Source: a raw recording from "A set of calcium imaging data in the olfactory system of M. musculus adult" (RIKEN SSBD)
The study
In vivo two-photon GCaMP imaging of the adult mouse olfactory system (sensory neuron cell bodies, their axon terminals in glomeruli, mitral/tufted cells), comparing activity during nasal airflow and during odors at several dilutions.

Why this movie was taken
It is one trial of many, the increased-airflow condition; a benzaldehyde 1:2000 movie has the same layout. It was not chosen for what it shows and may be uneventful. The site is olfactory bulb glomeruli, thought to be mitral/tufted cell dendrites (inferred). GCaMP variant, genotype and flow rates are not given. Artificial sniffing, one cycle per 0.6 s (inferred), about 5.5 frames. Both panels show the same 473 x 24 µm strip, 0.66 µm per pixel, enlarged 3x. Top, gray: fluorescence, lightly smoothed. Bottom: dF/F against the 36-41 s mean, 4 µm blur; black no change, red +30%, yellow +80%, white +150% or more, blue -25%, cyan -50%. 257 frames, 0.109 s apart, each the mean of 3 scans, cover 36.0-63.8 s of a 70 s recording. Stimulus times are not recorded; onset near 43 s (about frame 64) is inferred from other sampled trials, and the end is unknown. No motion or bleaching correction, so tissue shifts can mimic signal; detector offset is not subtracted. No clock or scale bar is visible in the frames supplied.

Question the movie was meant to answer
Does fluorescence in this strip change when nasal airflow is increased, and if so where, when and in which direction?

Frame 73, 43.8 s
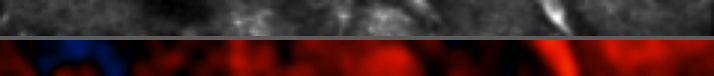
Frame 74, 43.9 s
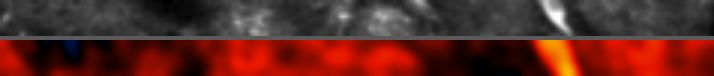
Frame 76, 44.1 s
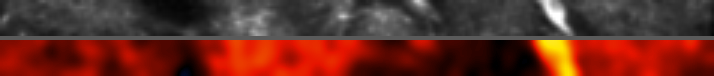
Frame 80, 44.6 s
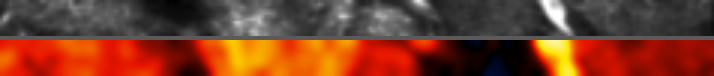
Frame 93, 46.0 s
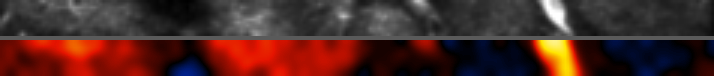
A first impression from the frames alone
Neighbouring tufts encode the airflow differently: one adapts, one gains a lasting offset under an almost unchanged sniff rhythm. Seen: the mottled tuft climbs to about 55% at 44.6-44.7 s and is near baseline by about 50 s. The rounded tuft next to it gains about 10-15% until about 55.5 s. Its swing is about 14-18% before onset, about 20% during and about 17% afterwards, and its peaks keep the 0.6 s spacing with no phase reset. Airflow therefore acts on it mostly as an additive shift, not a gain change. Known: glomeruli receive axons of different receptor types. Inference: two input components, a phasic inhalation drive that is already near its ceiling and a slower tonic drive, could do this. A ceiling on glutamate release or presynaptic inhibition could hold the swing constant.

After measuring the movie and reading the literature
Stronger airflow also enlarges the sniff rhythm
In one trial with stronger nasal airflow, one glomerulus flared up and settled while its neighbour stayed brighter for about 11 seconds, and the neighbour's sniff-by-sniff swing also grew by about 30%, so the airflow did not simply add a constant signal.

The tests that would settle the cause (repeat airflow trials, separate flow and sniff-rate changes, a red reference, nasal block) cannot be run here. There is one airflow trial, so everything below concerns one pair of tufts.

Each bulb glomerulus gathers axons of one receptor type, so neighbours can respond differently to the same air. The claim was that one neighbour adapts while the other gains a lasting offset with an almost unchanged sniff rhythm, so that airflow adds to that rhythm rather than scaling it.

The first half holds. The mottled tuft jumps about 70% and is near its pre-onset level by 53-55 s; the rounded tuft holds about +18% until the response ends near 56 s. The border recurs in the benzaldehyde movie. Lateral motion is far too small to make the pulses; axial motion is untested.

The second half fails. The rounded tuft's swing goes from 24.7% to 32.1% and back to 27.3%. All 18 airflow sniffs exceed the largest of the 12 before them. The ratio is 1.28 (1.23-1.35), while the same test returns 0.98 on a synthetic constant-swing trace. Frame averaging, display gamma and saturation do not produce it. The rhythm keeps its frequency but arrives about 17 ms later. A hard ceiling on the sniff response is not supported.

A gain increase is the simplest account, but it is inferred. The airflow waveform is the earlier one stretched by 1.31 and raised by 0.18, as scaling around a dim floor would give, and one mean-swing line describes the 41 sniffs better than constant swing. Against it, mean and swing hardly covary within the airflow period (r=0.29), the floor differs between halves of the tuft and is dimmer than nothing in the strip can verify, and the slope before onset overpredicts. In the benzaldehyde movie, swing falls to a third in 18 of 18 sniffs while the mean falls only about 11%, and one line does not fit. A tonic drive plus a modest phasic increase, or a nonlinear indicator, would look alike.

The adaptation contrast also needs caution. At response end the mottled tuft falls 21-22 points, more than the rounded one, so it may still have been driven over a sinking baseline, or have undershot. Inside the rounded tuft the left side decays while the right edge grows, so the stable offset partly averages opposite trends.

Diverse airflow responses between glomeruli are reported by a later paper's account of the inferred source, and adapting, tonic and inhalation-linked mixtures are known for odors (PMC8059884). The source could not be opened. This is an ordinary example of known diversity, with the additive reading corrected.

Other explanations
1. Additive shift with constant swing: rejected for this trial. Swing ratio 1.28 (1.23-1.35), 18 of 18 sniffs above the earlier maximum; synthetic additive control 0.98.
2. Two components, a tonic offset plus a modest phasic gain (about 25%): not excluded. One condition cannot separate it from gain around a floor. The odor movie shows that mean and swing can uncouple, which favours this family, though odor-driven inhibition may be a different process.
3. Hard ceiling on phasic release: contradicted, the swing grows about 28%; partial saturation possible.
4. Indicator nonlinearity magnifying a constant calcium swing: about 10%, not testable without variant and calibration. An additive calcium change is therefore not excluded, only an additive fluorescence change.
5. Motion or focus: lateral motion excluded as the cause of the pulses; measured sniff-locked x shift is 0.02 native px (0.04 µm), and a shift of 0.06 movie px (the same distance) in either direction changes this region by about 0.04% in total, against a 24% swing. Axial motion untested; slow axial drift could add to the rising right edge. No red reference.
6. Light from the mottled tuft: may explain part of the early left-side decay and lag (its phase is 34 degrees later before onset), not the sustained offset.

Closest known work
Nearest opened: PMC8059884. Same: tonic and inhalation-linked components and adapting, facilitating or suppressed dynamics differing between glomeruli on mitral/tufted dendrites. Differs: odors, glutamate imaging (with red calcium indicator). Left as new: only one airflow example in which swing and mean rise together.
PMC13116878 (opened). Same: glomerulus-specific airflow-driven activity, summarising Iwata 2017 and Carey 2009. Differs: basal ratio maps, no swing/offset analysis.
PMC8578712 (opened). Same: inhalation-linked transients on a sustained signal; presynaptic inhibition sets gain. Differs: odors and drugs.
PMC3027679 (opened). Same: imposed nasal flow changes bulb activity. Differs: rat electrophysiology; slow field potential without odor did not change with flow.
PMC6597857 (opened). Same: artificial inhalation and GCaMP imaging. Differs: clean-air responses were rare.

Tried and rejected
Could the processing have made it? Averaging three scans attenuates a 1.67 Hz swing by about 5% (factor 0.947) equally in all windows, so it cannot create the increase. Display gamma: ratio 1.26-1.34 for exponents 1-1.5; no saturated pixels in the rounded tuft. No duplicate frames. Detector offset leaves the ratio unchanged. The excerpt (36-63.8 s) and thin strip cannot rule out slow baseline drift or axial drift, which could alter the offsets, the mottled tuft's 'return to baseline' and the rising right edge.
Also checked: motion, neighbour subtraction and synthetic controls, per-column maps, cycle-waveform regression. The mottled tuft's early swing (17.1±1.4% against 13.3±0.8%, 4 sniffs) was too noisy to decide its gain. Phase is not comparable between movies because the sniff clock is not recorded.

